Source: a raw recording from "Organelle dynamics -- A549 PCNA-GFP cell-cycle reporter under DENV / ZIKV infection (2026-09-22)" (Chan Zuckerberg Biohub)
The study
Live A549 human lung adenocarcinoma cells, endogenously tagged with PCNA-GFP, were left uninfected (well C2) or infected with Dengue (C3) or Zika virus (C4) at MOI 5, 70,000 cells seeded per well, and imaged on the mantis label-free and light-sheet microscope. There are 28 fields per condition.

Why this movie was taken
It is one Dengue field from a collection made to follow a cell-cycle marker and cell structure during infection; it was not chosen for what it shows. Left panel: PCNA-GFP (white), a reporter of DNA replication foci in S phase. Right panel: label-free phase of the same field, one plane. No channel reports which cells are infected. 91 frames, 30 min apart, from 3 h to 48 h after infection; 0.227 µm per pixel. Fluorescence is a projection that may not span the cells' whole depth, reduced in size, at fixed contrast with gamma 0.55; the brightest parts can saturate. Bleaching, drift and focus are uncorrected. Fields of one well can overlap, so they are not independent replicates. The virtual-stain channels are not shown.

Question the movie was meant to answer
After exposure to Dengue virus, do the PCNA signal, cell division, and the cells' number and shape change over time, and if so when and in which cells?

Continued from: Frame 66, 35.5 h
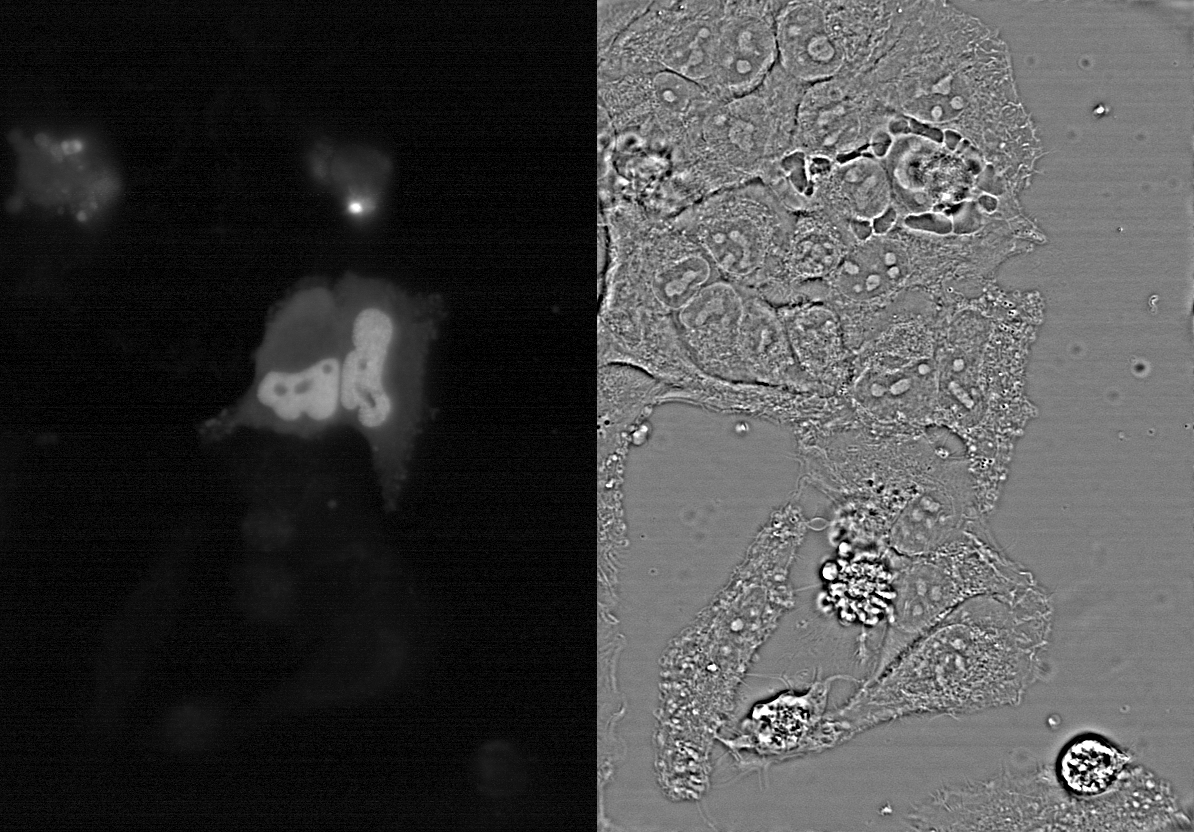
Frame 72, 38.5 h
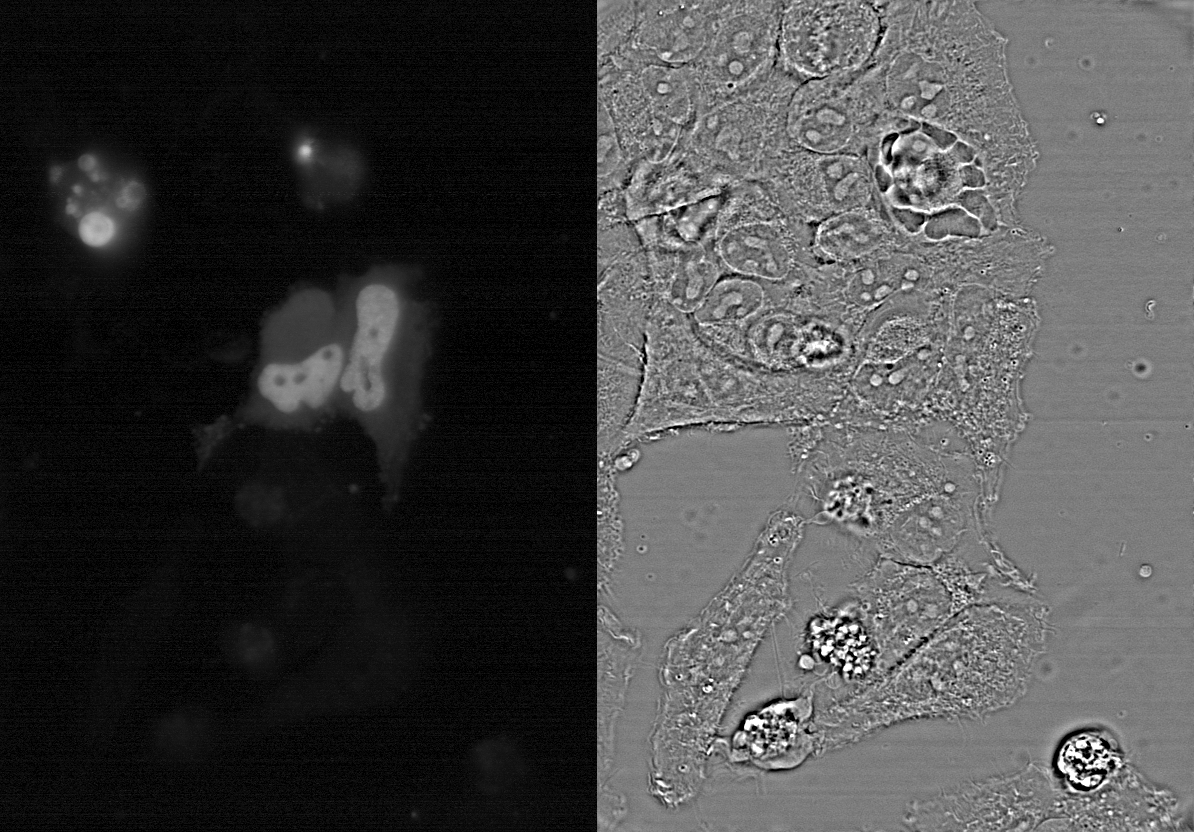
Death and division continue side by side, and the tagged cell that died without dividing now fragments as an apoptotic cell would. By 36 h its PCNA sits in rounded bodies, several with bright shells, and one large bright body persists to 38.5 h. Recorded signal doubles as that body appears, so it probably came into the imaged depth and was not formed then. The dim centres may be condensed chromatin or vacuoles excluding PCNA. The retained signal suggests the membranes around these bodies still hold protein in.

A weakly tagged cell near the lower edge of the upper cluster, probably one of the small daughters born at about 29 h, turns round and granular at 36 h, then shrinks by 37 h to a refractile remnant. This is probably apoptosis; by 38.5 h the remnant lies against a neighbour's nucleus, perhaps engulfed. At the top of the cluster, another cell loses its nucleoli and rounds by 38 h with a band of condensed clumps across it, still there at 38.5 h, most like chromosomes at a metaphase plate.

The older remnant's PCNA spot moves to its opposite side by 36.5 h, so the debris probably tumbles within its enclosure. The tagged sisters scarcely change: one has kept the same faint grain for about 14 h without passing through S-phase patterns, so it is not actively replicating.

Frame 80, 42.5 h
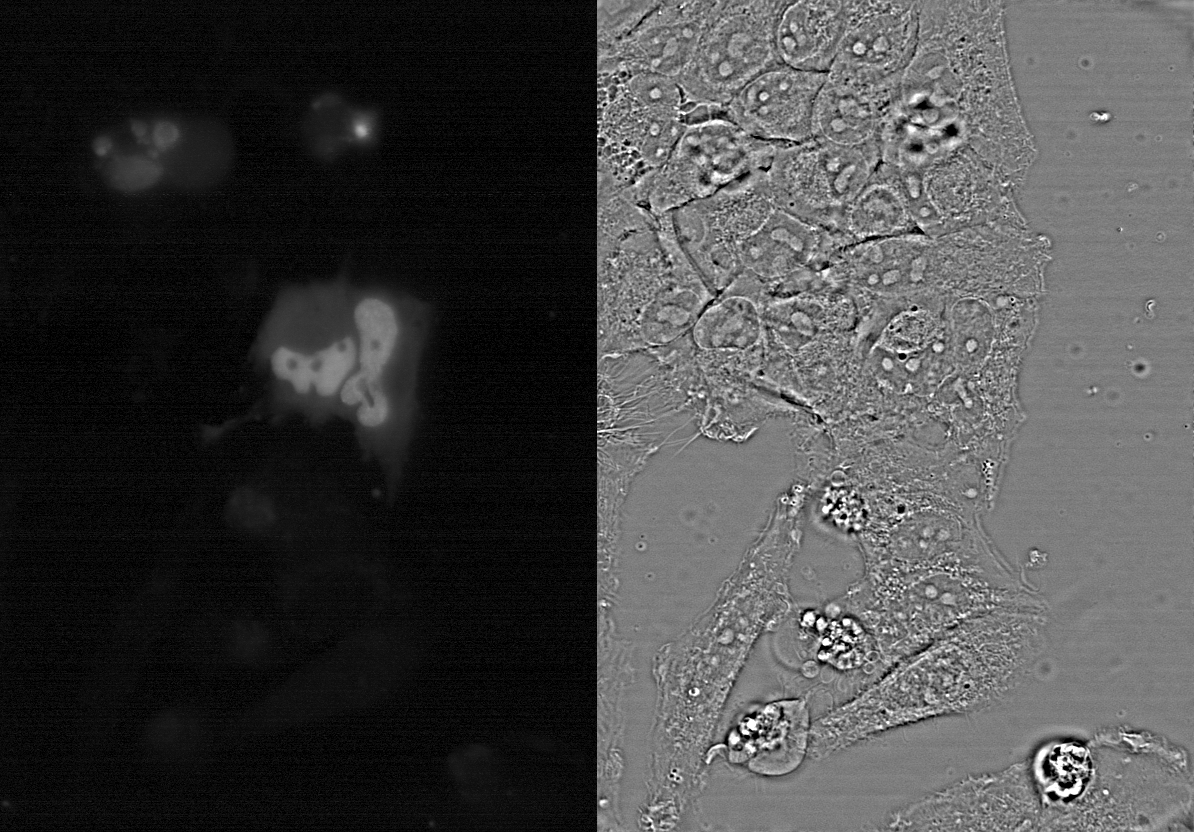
The tagged apoptotic cell begins losing the barriers inside its corpse. Its largest PCNA body keeps a bright shell through 40.5 h; by 41 h that signal is dimmer and spread through a larger rounded compartment, leaving a smaller shell inside, and by 42.5 h faint PCNA extends farther. One membrane probably ruptured into an enclosing one, as in secondary necrosis or breakdown after engulfment. The sudden spread argues against bleaching alone, though focus may contribute to the dimming.

The rounded cell at the top of the cluster divides: its chromosome band is gone at 39 h, when a cleft separates two bodies, and by 39.5 h each has flattened around a nucleus with re-forming nucleoli.

The older corpse remains a cluster with its PCNA spot, but the vacuoles or spaces around it close by 40 h, so neighbours probably sealed against it. Similar small clear vacuoles or gaps collect by 42 h around a living, weakly tagged cell at the cluster's outer side. The small remnant at the lower edge loses refractility by 42–42.5 h, consistent with digestion or a focus change.

The tagged sisters remain lobed, without clear S-phase progression or mitosis. A cell at the cluster's outer edge retracts at 42–42.5 h, leaving many fibres but keeping a flat, intact nucleus, so this is not mitotic rounding; its fate is unclear.

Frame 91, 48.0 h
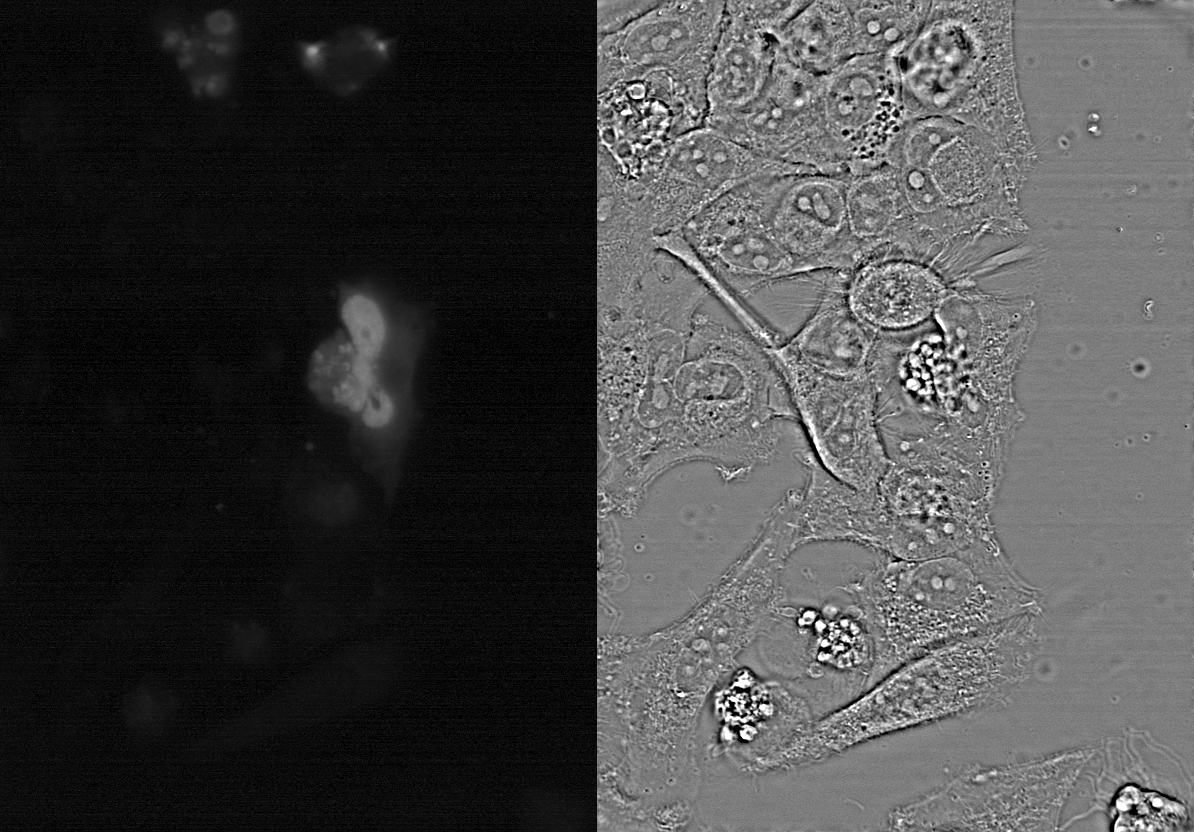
One tagged sister now dies, about 34 h after birth. It was the one that never showed replication foci. Through 46 h it stays spread, but its smooth, lobed nucleus has shrunk in area by more than a quarter since 24 h while its sister's has not. By 47 h its body has contracted, trailing a PCNA-filled retraction fibre, and its nucleus has collapsed. By 48 h PCNA lies in a small mottled mass with bright specks, and phase shows a refractile blebbed cluster. Apoptosis fits best; the specks are probably nuclear fragments, not replication foci. Its sister survives with an intact lobed nucleus and no clear S-phase progression.

Two weakly tagged cells die as well. The one ringed by clear vacuoles or gaps draws into a scalloped centre inside a widening honeycomb from 43 h, keeps its nucleoli to 47.5 h, and is a blebbed remnant at 48 h. In the separate group below, a spread cell collapses into blebs by 45 h.

The tagged corpse loses its broad, faint PCNA compartment between 45 and 46 h, leaving only small bodies and supporting further membrane failure. Beside the dying sister, another cell rounds with retraction fibres by 48 h, possibly entering mitosis. The outer-edge cell has respread with one intact nucleus, so its retraction was reversible. Dengue cannot be assigned to any of these deaths without an infection marker.

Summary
A549 cells use PCNA as a replication clamp, so its nuclear pattern tracks S phase. Three tagged cells took different paths. The lower cell was replicating at 3 h, reached G2 by 10 h, opened its nuclear envelope at 12.5 h and had divided by 13 h. The middle cell entered S phase at 6 h and still had foci at 12 h, but collapsed and fragmented at 12.5–13 h. The upper cell replicated from about 4 to 19 h, stayed in apparent G2, and died at about 34 h without dividing. Of its two tagged daughters, the lower cell left one that began replicating at 18 h, lost its clear foci after 6 h and kept only a faint grain, and one that never showed foci and died at 47–48 h. Neither divided.

Weakly tagged cells divided about a dozen times, from 3.5 h to 39 h. Apart from the middle cell, all clear deaths began at or after 24 h. Three of four daughters born in the lower group at 13–15 h probably died 11–22 h later. Neighbours spread around some corpses and may have engulfed them. Proliferation and probable apoptosis therefore coexisted for much of the movie.

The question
Partly. PCNA, division and shape all change over time. Exposure did not stop cycling generally: the upper cell's 15 h S phase matches the 14–17 h of seven uninfected cells followed from entry to exit, and the lower cell's G2 of about 2.5 h lies within the 1.5–4 h seen before mitosis there. Two tagged cells fall outside this: the upper one, with 15 h in G2, and the daughter, with 6 h of foci. By 33.5 and 48 h, lobed nuclei, refractile blebbed corpses and dim PCNA fragments are prominent. Late dimming mixes bleaching and focus, since nuclear signal dips and partly recovers between 36 and 40 h. Cells covered about half the field early and two thirds late. Three uninfected fields filled almost completely and kept their tagged nuclei, while another field of the Dengue well levelled off near 63% cover and had no tagged nucleus after about 38 h. Starting density differed and fields are few, so this is only suggestive. Infected cells are unidentified, so Dengue's contribution to any one fate remains unanswered.

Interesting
1. Two tagged cells left the normal timetable, one in G2 and one in S phase, and the sisters' nuclei grew steadily more lobed from about 17 to 46 h. In HeLa cells slowed with hydroxyurea, PCNA likewise stays in many small foci without a mid or late pattern (PMC3447815), so replication stress is a candidate for the daughter; inherited mitotic damage or infection are others. The timing is fairly certain, the cause is not. EdU, γH2AX, p21 and lamin staining with viral NS3, matched to lineages in C2, would test it.

2. A honeycomb of clear vacuoles or fluid gaps ringed the upper tagged cell at 28.5 h, the oldest corpse at about 34–39 h, and a weakly tagged cell that died at 48 h. Zika infection can cause ER-derived vacuoles and paraptosis-like death in other human cells (PMC9555206), but gaps opening as a cell shrinks from its neighbours would look similar. One corpse's PCNA spot also moved inside its enclosure, suggesting engulfment more than digestion. Membrane, ER and LAMP1 labels with a pH-sensitive corpse dye and viral RNA detection would distinguish these, and the same rings should be sought in C2.

3. Perinuclear bodies in the lower cells appeared at about 8.5 h, enlarged by 16.5 h and faded by 24 h, and the cell beside the upper ones divided at 25.5 h; similar bodies lie beside another nucleus at 48 h. They may be lipid droplets, which Dengue depletes by autophagy in other cells (PMC3185800), or vacuoles. Their turnover is clear, their identity is not. A far-red lipid dye, endosomal markers and NS3 staining would test this.

